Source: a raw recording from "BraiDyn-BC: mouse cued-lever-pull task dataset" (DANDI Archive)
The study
The collection pairs wide-field calcium imaging of mouse dorsal cortex with behavioural measurements while 25 water-restricted, head-fixed mice learn over 15 sessions to pull a lever after a tone for water. The same mice were also imaged at rest and, after training, under anaesthesia during sensory stimulation.

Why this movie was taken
It is one of many resting recordings, not chosen for what it shows. Male VGluT1-Cre::Ai162 mouse VG1-GC#117, 193 days old, awake and satiated after training day 1; no tones or rewards, lever free to pull. GCaMP6s in excitatory neurons, seen through intact skull, reports population activity, not single cells. Olfactory bulbs at top, visual cortex at bottom, left hemisphere on the left. Left panel: blue-excited fluorescence, fixed contrast. Right panel: blue minus violet dF/F against each pixel's 25th percentile in the clip, -6.0% (black) to +28.2% (white); brighter = more active. Some blood-flow signal may remain on vessels. The clip covers 0-59.4 s in 199 frames, each averaging 9 raw frames (about 0.3 s), so faster changes are blurred. Motion-corrected by the authors; no bleaching correction by the movie makers. No spatial scale. Brief lever pulls recur throughout (e.g. 0.9-1.3, 20.7-21.4, 42.9-43.4, 57.0-57.4 s); lick contacts at 49.9 and 57.2 s.

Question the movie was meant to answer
How does activity across the dorsal cortex vary at rest, and does it relate to spontaneous movement?

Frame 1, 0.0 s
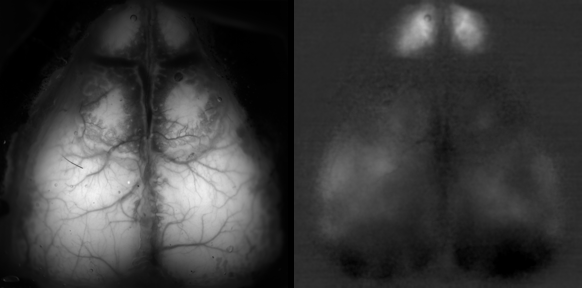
The dorsal cortex of this awake, head-fixed mouse is a sheet of interconnected areas: frontal and motor cortex behind the olfactory bulbs, somatosensory cortex further back and to the sides, retrosplenial cortex along the midline and visual cortex at the rear. VGluT1-expressing excitatory neurons carry GCaMP6s, which brightens as calcium enters during spiking and decays over hundreds of milliseconds, so each patch sums many cell bodies and their processes. In other awake mice, callosal and thalamic connections make the two hemispheres largely covary, and spontaneous movements modulate activity across the brain (PMC10620084). With no tones or rewards, the recording asks how much of this variation follows self-initiated pulls, licks and body movement, which a load sensor follows in 2 s averages.

At this moment, during a brief recorded pull (0.0-0.2 s) with little body movement, activity is uneven. Both olfactory bulbs are about 12% above baseline, probably mitral and tufted cells driven by breathing or sniffing, perhaps left over from a movement before the clip; respiration is not measured. Lateral, probably somatosensory, cortex is modestly raised on both sides, more clearly on the left, while frontal cortex lies near baseline. Visual cortex on both sides is below its own 25th percentile, most deeply on the right. That suggests a quiet posterior phase, although residual blood-volume signal or slow drift could contribute.

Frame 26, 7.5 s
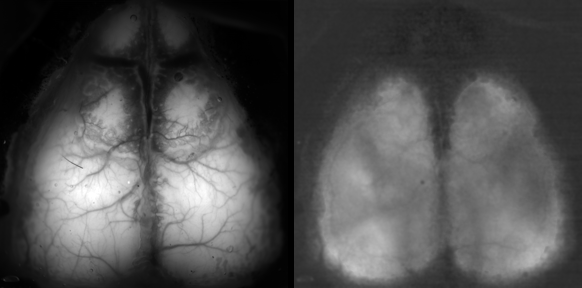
The cortex passes through several distinct patterns with the body almost still, ending in a near-global rise. At 1.2 s, during the recorded pull, frontolateral cortex is active on both sides, more strongly on the right. By 2.4 s anterior motor cortex and lateral somatosensory bands are raised too, and by 3.6 s most areas are near or below baseline. This timing fits a sensorimotor response to the pull, but one pairing cannot establish it.

Visual cortex then fires in brief pulses: led by the right at 4.2 s, on both sides and strongest at 5.4 s (about 20%), and again at 6.3 s, mainly on the left. It is near baseline at 4.8 and 6.9-7.2 s and much weaker at 6.0 s. Frontal cortex joins the second pulse but not the others. The early visual low was therefore a passing phase. With so little body movement, local or thalamic rhythms, or eye movements that are not measured, are likelier drivers than whole-body action.

At 7.5 s almost the whole cortex rises within one frame, most in visual and left lateral cortex. A brief pull is recorded at 7.5 s, so pull-related or arousal input could drive it, though the order within the frame is unresolved. The bulbs, bright at first, fall below baseline by 2.4 s and do not share this state.

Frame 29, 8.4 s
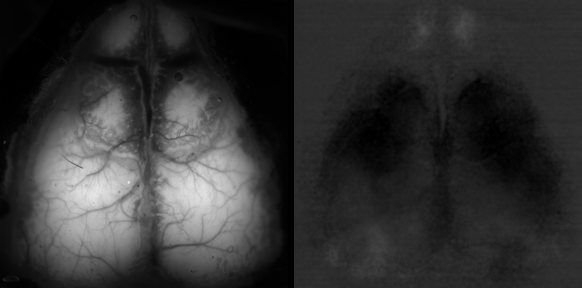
The near-global activation ends abruptly, with frontal and sensorimotor cortex quieting before visual cortex. By 7.8 s visual cortex has climbed further on both sides, most strongly on the left, while frontal areas have begun to dim. By 8.1 s frontal and central lateral cortex are near or below baseline and only posterior and left lateral cortex remain raised. By 8.4 s these have faded too, and motor and adjoining somatosensory cortex have dropped well below baseline on both sides.

Such a steep fall is quick for GCaMP6s, so excitatory neurons probably reduced their firing together across areas, through lost common drive or recruited inhibition. Imperfect blood or motion correction could exaggerate the undershoot, so its depth is not a measure of silence.

The rise began with the brief pull at 7.5 s, but no pull coincides with the collapse and the load sensor stays low, so the cortex probably ends this state by itself. The olfactory bulbs climb by only about 2%, too little to show that they follow separate drive.

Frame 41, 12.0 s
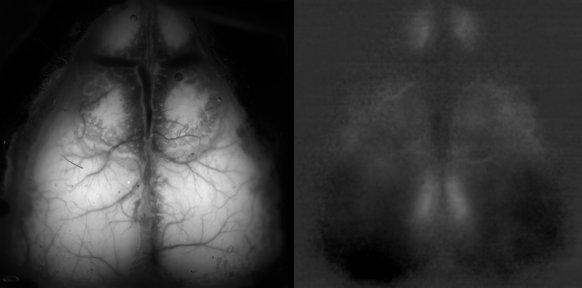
The cortex bottoms out, recovers through lateral sensory areas, then shifts its activity to retrosplenial cortex. By 9.0 s the fall has spread into visual cortex, leaving nearly all of the dorsal cortex far below baseline. Recovery starts locally: at 9.6 s right lateral, probably somatosensory, cortex rises, and by 10.2 s it extends medially, with a weaker counterpart on the left. This one-sided lead could reflect whisker or limb input, though neither is measured here. By 10.8 s the hemispheres are more even, probably helped by callosal or shared thalamic drive, and the rise fades by 11.4 s. No pull is recorded through this cycle and the load sensor stays low, so it unfolds without large body movement.

At 12.0 s retrosplenial cortex is active symmetrically beside the midline, with frontal cortex mildly raised and visual cortex low, deepest on the left. The midline sinus stays dark between the two bands, so neurons are a likelier source than blood. In other mice, retrosplenial and frontal midline areas form a network often opposed to sensory cortex, which this resembles.

The bulbs sink back to baseline by 9.3-9.9 s, then drift up to about 5% by 11.1 s, a slow change that does not follow the cortical cycle.

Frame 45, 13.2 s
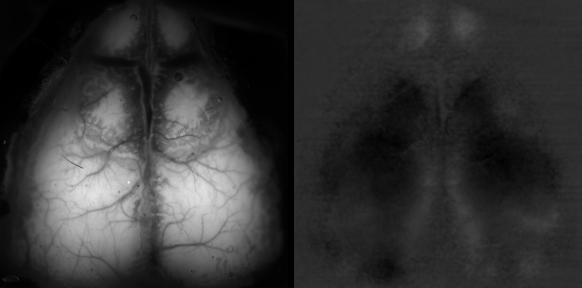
Frontal, motor and somatosensory cortex fire a brief, strong burst on both sides that spares posterior visual cortex, then fall below baseline. Within one frame of the retrosplenial pattern, at 12.3 s, excitatory populations are highly active in frontal and motor cortex (about 17-20%), most strongly on the right, and along the posterolateral margins. Retrosplenial cortex stays raised, so it leads or joins the burst rather than opposing it, weakening my opposed-network reading. The burst eases at 12.6 s and is nearly gone by 12.9 s, lasting longest in posterolateral cortex.

By 13.2 s motor and adjoining somatosensory cortex are well below baseline while visual cortex has mostly recovered from its low, reversing the front-to-back balance. No pull is recorded near the burst and the load sensor stays low, so a large body movement is unlikely; a small face movement, an arousal surge or an intrinsic network event could drive it, with inhibition ending it. Abnormally synchronous bursts, which in some GCaMP6 lines favour this anterolateral territory and usually miss visual cortex (PMC5604087), are an alternative that 0.3 s sampling cannot exclude.

The bulbs dip by about 2% at burst onset, within their usual fluctuation, so no coupling to the burst is shown.

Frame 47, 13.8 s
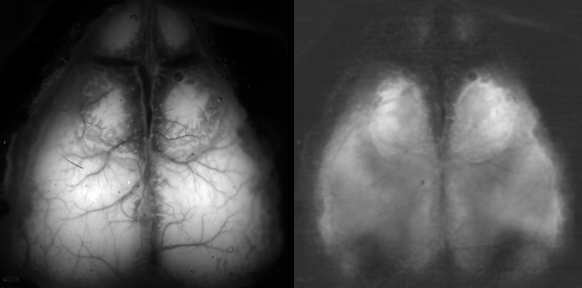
Frontal, motor and somatosensory cortex fire a second strong bilateral burst, about 1.5 s after the first and with much the same layout. Posterolateral cortex leads slightly: at 13.5 s it brightens on both sides, more on the right, while motor and adjoining somatosensory cortex are still deeply suppressed. By 13.8 s excitatory populations are most active in frontal and motor cortex and strong along the lateral margins, while part of visual cortex on each side stays low. Going from trough to burst within one 0.3 s frame is too fast for blood flow, so near-synchronous spiking is the likely source.

A brief pull is recorded in this same frame, at 13.8 s, whereas the first burst had none. Forelimb action may therefore accompany this pattern but is not required for it, and the order of pull and burst within the frame is unresolved. The first burst followed retrosplenial activity, so different regions can precede a similar pattern. That suggests a shared, recruitable network, perhaps rebounding from suppression. The stereotyped recurrence also keeps abnormal synchrony plausible; without EEG or face video, these cannot be separated.

The bulbs change by less than 1% at burst onset, so they give no sign of coupling to it.

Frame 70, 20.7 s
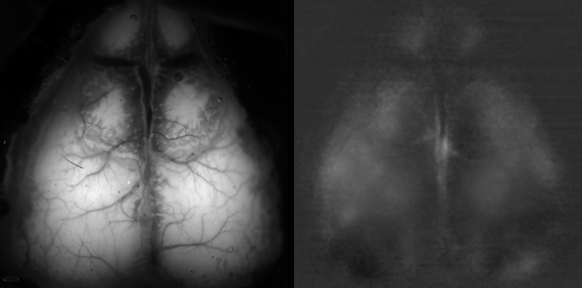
Activity moves from the frontal burst into posterior cortex as the mouse moves its body and pulls, then settles into a weaker, mixed state. By 15.0 s frontal and motor cortex are far below baseline, while paired medial patches, probably trunk or hindlimb somatosensory or parietal cortex, and visual cortex are active on both sides. The patches peak near 20% at 15.3-15.6 s, during pulls at 14.9-15.1 and 15.7-15.9 s and a rise in body load, and persist weakly at 16.2 s. Sensory feedback from the body or arousal is therefore a likely drive for this sustained posterior activity. It has largely faded by 17.4 s, as the body stills.

Left frontolateral cortex rises briefly at 16.8 s, and frontal cortex recovers mildly on both sides by 18.3 s. At 20.7 s, as the next pull begins, lateral, probably somatosensory, cortex is modestly raised, more on the left, but it was already raised at 19.5 s, so the pull need not have caused it. The bright midline follows the sinus and its branches, which suggests residual blood signal.

The bulbs climb with the patches to about 12% at 15.3 s and outlast them, returning to baseline by 18.0 s. That fits faster breathing or sniffing with movement; respiration rises with locomotion in other mice (PMC6893036).

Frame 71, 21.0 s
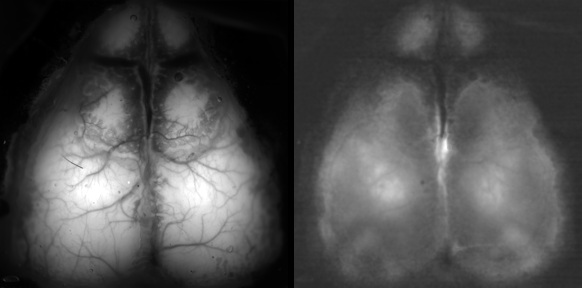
Excitatory populations across most of the dorsal cortex become more active together within one frame of the recorded pull's start. The rise is strongest in paired patches, probably trunk or hindlimb somatosensory or parietal cortex, and slightly greater on the left. Blue-excited fluorescence also brightens there, by about 16%, so this is not just a product of the violet subtraction. Lateral and frontal cortex rise less, medial motor cortex remains comparatively low, and left visual cortex recovers from its dip.

The timing fits body-wide sensory feedback, postural movement or arousal accompanying the pull, not a response confined to forelimb cortex. The load sensor is more than twice its average in this period. Similar patches appeared at 15.0 s, also with pulls and body movement, whereas the first pull, with little body movement, favoured frontolateral cortex. The patches may therefore follow movement of the body more than the lever action itself.

The midline sinus and a posterior vessel brighten too, so residual blood signal or brain motion in depth probably contributes to the diffuse rise; sideways shift is negligible. The bulbs again rise with the moving body.

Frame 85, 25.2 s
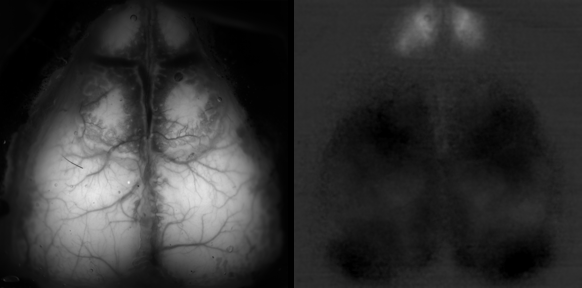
The cortical response grows and lasts while the mouse keeps moving, shifts backward, then collapses. At 21.6 s, just after the first pull ends, excitatory populations are strongly active in the paired medial patches and in frontolateral cortex, while medial motor cortex stays comparatively low. Further pulls follow at 22.0-22.2 and 23.5 s, with body load more than twice its average. By 22.5 s right posterolateral cortex and the rear of visual cortex join, and the patches reach a second peak of about 27% at 22.8 s. Frontal areas fade by 23.1 s, yet the patches and posterior cortex remain intense. This means continued spiking rather than GCaMP6s decay, probably from ongoing body movement, sensory feedback or arousal.

The midline sinus dims by 22.2 s and brightens again at 22.5-23.1 s, so its signal recurs as movement continues. Vessels cross the patches as dark lines, so neurons are the likelier source there.

Posterior activity fades from 23.4 s, and by 25.2 s cortex is below baseline, deepest in motor with adjoining somatosensory cortex and posterolateral visual cortex. Lost drive or inhibition could explain this, with delayed, undercorrected blood inflow deepening it. The bulbs peak with the patches, are still near 14% at 24.3 s and fall to 6% by 25.2 s, so they outlast the cortex by about a second.

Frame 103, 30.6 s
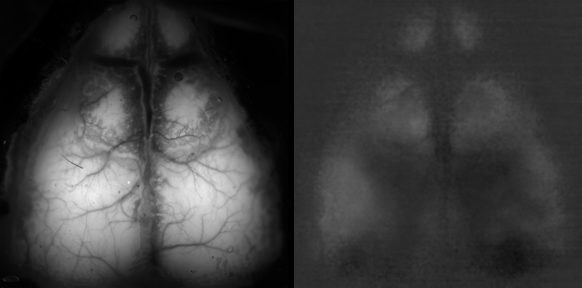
The cortex recovers from its collapse and switches from posterior to frontolateral activity while the body is still. At 26.1 s frontal bands and the paired medial patches are mildly raised, and visual cortex is active, slightly more on the left. By 27.0 s the patches and visual cortex dominate on both sides. At 27.9 s frontal or motor cortex and lateral, probably somatosensory, cortex are active together at about 5-8%, with left posterior visual cortex still high.

Visual cortex then sinks at 28.8 s. At 29.7 s a second frontolateral rise forms an arc around the now-suppressed medial patches, weakening by 30.6 s while left lateral cortex stays raised. Frontal and lateral areas probably share long-range connections, perhaps engaged by whisker or face movement, while the patches lose drive or are inhibited. No pull or lick is recorded here and the load sensor stays at 0.2-0.4 of its average, so this pattern does not need large body movement.

The bulbs stay at baseline through both frontolateral rises and begin to climb only at 30.6 s. With the body quiet, their low level fits movement-linked breathing better than an inverse link to frontal cortex.

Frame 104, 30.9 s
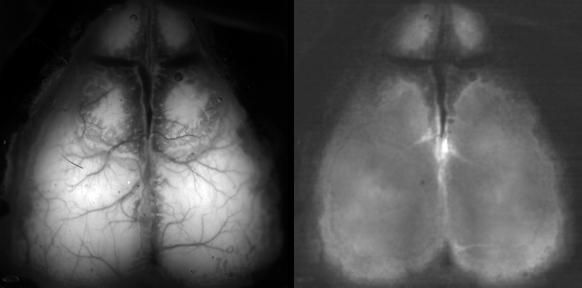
The whole dorsal surface rises within one 0.3 s frame as a recorded pull begins (31.0-31.2 s), and the pattern suggests a vascular or mechanical event overlaid on neuronal activation. The strongest increase is in the midline sinus and the veins joining it, which contain no neurons. The bulbs, frontal cortex and the previously deep right visual low rise too, so the regional pattern of 30.6 s is largely erased.

Body movement probably causes the sinus signal: the load sensor rises to about twice its average in this period. Movement could squeeze blood from the sinus, letting more fluorescence through than the violet correction removes. Blue-excited light there rises more than the corrected signal, as expected if violet-excited light rises too. In other mice, most dural vessels constrict during locomotion (PMC4181491). The surface vessels hardly shift sideways, so only motion in depth remains as a mechanical alternative.

Excitatory neurons probably contribute as well: soft bilateral patches in lateral, probably somatosensory or parietal, cortex do not follow vessels, and blue-excited fluorescence brightens there. Because the sinus also brightened at 21.0 s, the diffuse part of that rise deserves less weight as neuronal synchrony.

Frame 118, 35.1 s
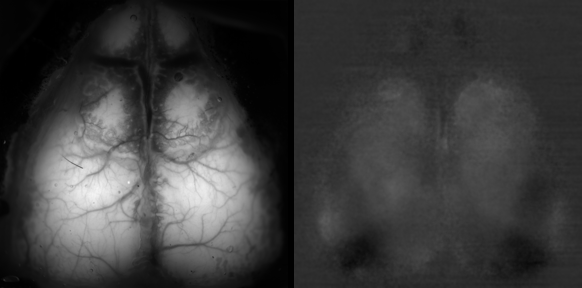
Excitatory populations now respond strongly on both sides, so the 30.9 s surge was the start of a neuronal event as well as a vascular or mechanical one. By 31.5 s the paired medial patches, lateral cortex and posterior visual cortex are intensely active while the sinus signal shrinks and vessels cross the right patch as dark lines, which blood signal alone would not produce.

Frontal cortex fades first, by 32.4 s. The patches and posterior cortex outlast it to 33.6 s, when the left patch is the more distinct, and almost all have faded by 34.5 s. This closely repeats the sequence around the 20.7 s pull. Here too a pull is recorded (31.0-31.2 s) with a strong rise in body load, and activity lasts more than 2 s beyond the pull. Body movement or an arousal surge, with lasting sensory feedback, is therefore a likelier driver than the lever action alone.

At 35.1 s frontal and central cortex recover slightly while posterolateral visual cortex is low on both sides, perhaps through inhibition or delayed blood inflow. The bulbs outlast frontal activity, then return to baseline by 34.5 s.

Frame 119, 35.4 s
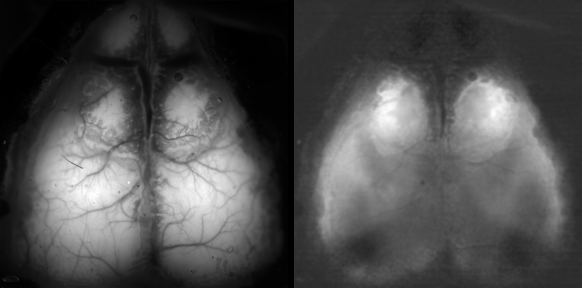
Frontal and motor cortex fire another abrupt bilateral burst, rising within one 0.3 s frame from about 4% to over 20%. Excitatory populations are most active in the lateral part of frontal cortex on both sides, and a weaker band continues along the lateral margins, probably through face and mouth somatosensory cortex. Central and medial parietal cortex rises far less, and posterolateral visual cortex stays low. The sinus remains dark relative to the cortex beside it and vessels cross the active areas as dark lines, so spiking is a likelier source here than the vascular or mechanical surge seen at 30.9 s.

The layout resembles the bursts at 12.3 and 13.8 s, which supports a recruitable frontolateral network. Frontal cortex was not deeply suppressed just beforehand and retrosplenial cortex was not selectively active, so neither rebound nor a retrosplenial lead is required. The next recorded pull starts at 35.7 s, as this frame closes, so premotor activity or an earlier part of the same movement could be the trigger, but abnormal synchrony remains possible. The bulbs stay low.

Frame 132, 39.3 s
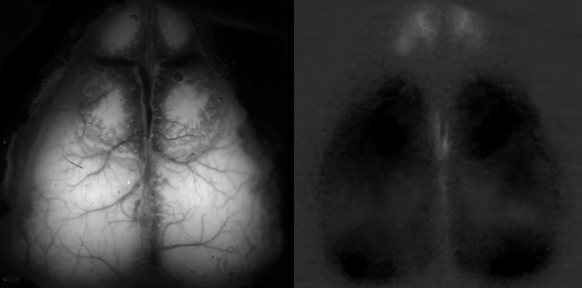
The frontal burst gives way to posterior activation as the mouse pulls and moves, then to a cortex-wide collapse. A pull begins at 35.7 s, just after burst onset. By 36.0 s frontal activity has eased while the paired medial patches, rear visual cortex and midline sinus brighten. The burst therefore preceded both the recorded pull and the peak of the vascular or mechanical signal, as motor activity would if it helped launch the movement. At 36.6-37.2 s frontal cortex is low while excitatory populations in the patches and visual cortex stay strongly active as the sinus dims, probably reflecting sensory feedback or arousal.

The posterior pattern again accompanies pulls (also at 36.5 and 37.7 s) and strong body movement, at 2.7 times the load average. Frontal cortex then fires again within one frame at 38.1 s, from about 0 to 11% on both sides, shortly after the 37.7 s pull, before nearly everything falls by 38.7 s. At 39.3 s motor and posterolateral visual cortex are lowest. Synchronized loss of drive or inhibition fits the speed, while blood inflow after several seconds of activity could deepen the trough. The sinus stays relatively bright, so its signal is not simply scattered cortical fluorescence.

The bulbs rise with posterior cortex and outlast it, as they did by 25.2 s.

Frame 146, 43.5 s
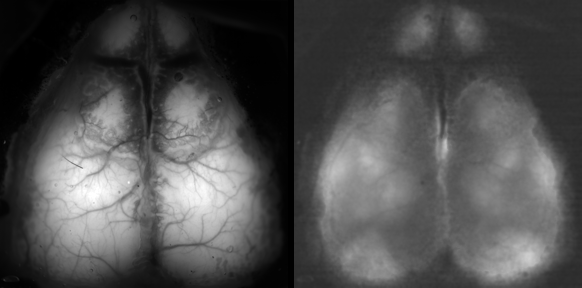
The cortex recovers from its collapse starting at the rear, settles into a weak state, then mounts a broad response around the recorded pull at 42.9-43.4 s. At 39.9 s frontal and lateral areas are still suppressed, but by 40.8 s visual cortex is active on both sides. Frontal and lateral, probably somatosensory, cortex rise mildly by 41.4 s as visual cortex fades.

As the pull begins, the midline sinus and its joining veins brighten most, while neuronal territory rises modestly, mainly in rear visual cortex. This vascular or mechanical signal again accompanies a measured movement, supporting that reading of 30.9 s. By 43.5 s excitatory populations are strongly active in lateral somatosensory and visual cortex on both sides and in the paired medial patches, with frontolateral cortex less raised and medial motor cortex lower. Limb feedback, posture or arousal could drive this, though the bright lateral rims may include brain motion.

Both this pull and that at 20.7 s precede widespread activity, but at this early stage the patches do not yet dominate as they did then. The bulbs sink to baseline by 39.9 s while the body is still, then rise with the pull response, so movement sets their level better than cortical activity alone.

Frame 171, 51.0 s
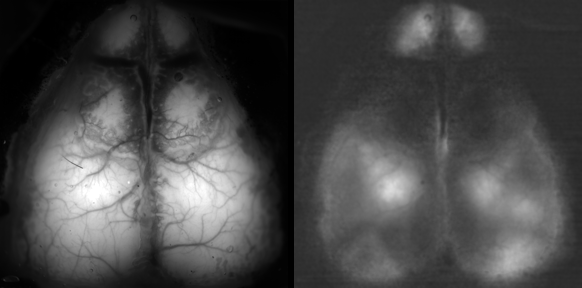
The pull response settles into the paired medial patches while further pulls continue, fades, and then a second movement recruits the same patches. By 44.7 s, with another pull (44.5-44.9 s) and raised body load, excitatory populations are most active there, especially on the left. One more brief pull is recorded at 45.2 s. Motor cortex is below baseline by 45.6-45.9 s while the patches and rear visual cortex persist, and little remains by 47.4 s.

Frontolateral bands rise abruptly on both sides at 48.0 s, more on the right, and last past 48.6 s with the patches low and the body nearly still. At 49.8 s the midline sinus and its veins brighten above a diffuse cortical rise, during a recorded pull (49.6-50.1 s) with a lick contact at 49.9 s. This again ties the vascular or mechanical signal to measured movement. By 51.0 s the sinus has dimmed while both patches and right visual cortex are strongly active and frontal cortex is low, so neurons probably remain driven by body movement, sensory feedback or arousal.

The bulbs dip to just below baseline by 47.4 s, then rise with this movement, as they did with the earlier pull.

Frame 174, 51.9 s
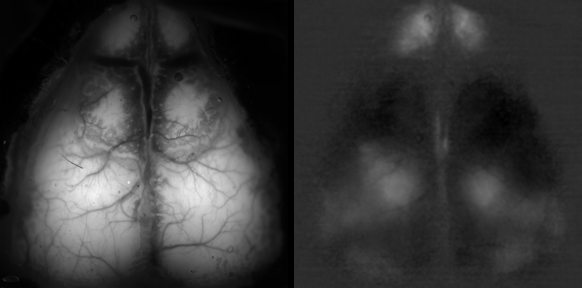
The cortical response to the 49.6-50.1 s pull and lick is now winding down from front to back, with the paired medial patches holding out longest. By 51.3 s motor cortex sinks below baseline, more on the right, and by 51.9 s the low deepens on both sides and extends into right lateral, probably somatosensory, cortex. Frontal excitatory neurons were barely raised at 51.0 s, so their drop is not just decay of leftover calcium signal. Inhibition or lost drive could cause it, and delayed, undercorrected blood inflow could deepen it.

The patches dim steadily, the left from a higher peak until the two nearly match, and right visual cortex loses most of its activity. This decline over about a second could be GCaMP6s decay after spiking has largely stopped, so the patches' persistence here need not mean continued sensory drive. The same front-first ending followed the 20.7 and 42.9 s pulls, suggesting a common sequence across movements. The bulbs ease only slowly, to about 7%, again outlasting frontal cortex.

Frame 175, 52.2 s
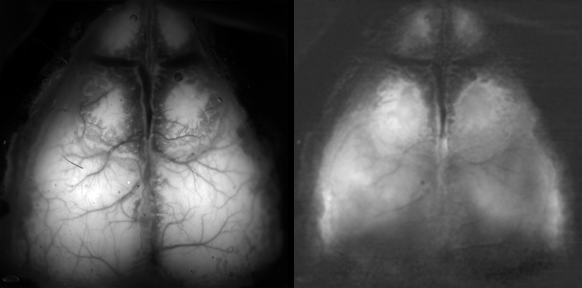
Frontal, motor and somatosensory cortex fire another abrupt burst, going within one 0.3 s frame from well below baseline to strongly active and cutting short the front-to-back wind-down. Excitatory populations are most active in left frontal and motor cortex and left lateral, probably somatosensory, cortex (about 21%). The right side rises less, except at its posterolateral margin, where brain motion may add to the rim. Visual cortex stays near or below baseline, and the paired medial patches no longer stand out.

The anterior sinus is dark and vessels cross the left hemisphere as dark lines, so near-synchronous spiking is the likelier source. Yet the middle of the sinus also brightens, from 2 to 14%, more than in the earlier bursts, so a small body movement may accompany this one. The layout repeats the earlier bursts, but the stronger side has switched from right at 12.3 s to left, so one fixed one-sided focus is unlikely. Rebound from suppression, a small movement or abnormal synchrony could each explain it; no pull or lick is recorded at this moment. The bulbs change by only about 1%, so they show no clear coupling to the burst.

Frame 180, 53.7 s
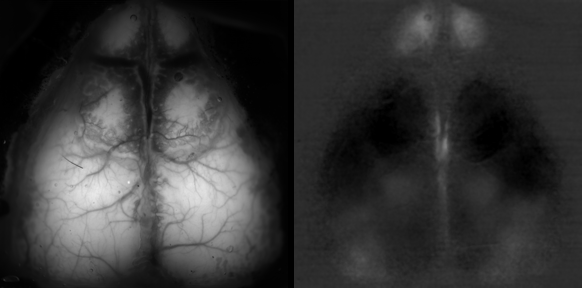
The burst ends within about 0.6 s, and frontal, motor and somatosensory cortex pass into deep bilateral suppression. Excitatory populations have already weakened by 52.5 s. By 52.8 s frontal and motor cortex are near baseline, with only lateral, mainly left, and posterolateral activity lingering, so the burst was probably a brief synchronous volley. Motor cortex drops below baseline by 53.1 s, and the low deepens and spreads into lateral somatosensory cortex through 53.7 s.

GCaMP6s decay alone would not undershoot the earlier level so far. Recruited inhibition or lost drive probably contributes, and blood inflow arriving about a second after the burst could add to it. The midline sinus holds its brightness through 52.5 s and fades more slowly than cortex, so its signal is partly separate from the volley.

Meanwhile visual cortex recovers from its low to mildly raised, and the paired medial patches stay slightly above their surroundings, so the suppression is regional. This repeats the front-to-back reversal at 13.2 s, suggesting that suppression commonly follows these bursts. The bulbs stay near 6% throughout, changing little while frontal cortex swings from burst to suppression.

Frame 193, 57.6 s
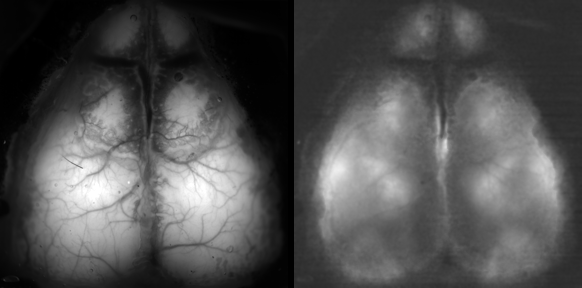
The cortex recovers from its post-burst suppression, then mounts another broad response around the listed pull at 57.0-57.4 s and lick at 57.2 s. At 54.3 s the low is widest, covering motor and lateral somatosensory cortex while posterior visual cortex stays raised. Frontal cortex recovers first, by 54.9 s, and by 56.4 s paired medial motor areas are mildly active. That could reflect movement preparation, but ordinary recovery would look the same.

As the pull begins, the midline sinus and its joining veins brighten over a diffuse, mainly lateral rise, again pairing the vascular or mechanical signal with measured movement. By 57.6 s excitatory populations are strongly active in lateral somatosensory cortex, the paired medial patches and frontal cortex on both sides. Blue-excited fluorescence brightens around the left patch, supporting real calcium entry, though brain motion may add to the lateral rims. The sequence resembles the 20.7 and 42.9 s pulls, so limb, mouth or postural feedback and arousal probably recruit a common network. The bulbs fade during recovery and rise with the pull.

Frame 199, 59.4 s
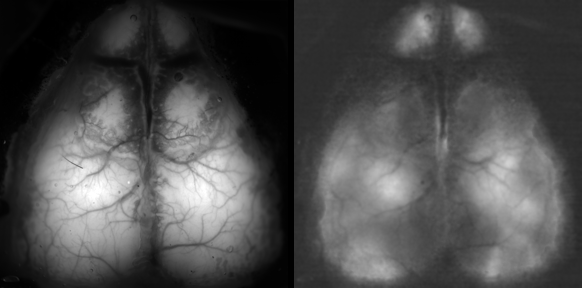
The pull response narrows to the paired medial patches and visual cortex, then a second movement interrupts its wind-down. By 58.2 s excitatory populations in the patches have strengthened as the sinus and left lateral cortex dim, which implies continued spiking after the pull and lick rather than only GCaMP6s decay. The load sensor averages 2.7 over the last two seconds, matching its highest in the clip, so continuing body movement may sustain it. Frontal and motor cortex fade by 58.5 s and are lowest at 58.8 s, slightly deeper on the left, while the patches and rear visual cortex stay active. This again fits the front-first sequence seen after earlier pulls.

At 59.1 s the midline sinus brightens abruptly over a diffuse rise, just after a brief pull recorded at 59.0 s, so the vascular or mechanical signal again goes with a measured movement. By 59.4 s the sinus dims while both patches and lateral, probably somatosensory, cortex strengthen slightly. The right somatosensory territory in front of its patch is more active than the left. Renewed sensory feedback or arousal probably re-engages neurons. Frontal cortex recovers only mildly. The bulbs climb as frontal cortex falls and stay high, again outlasting it.

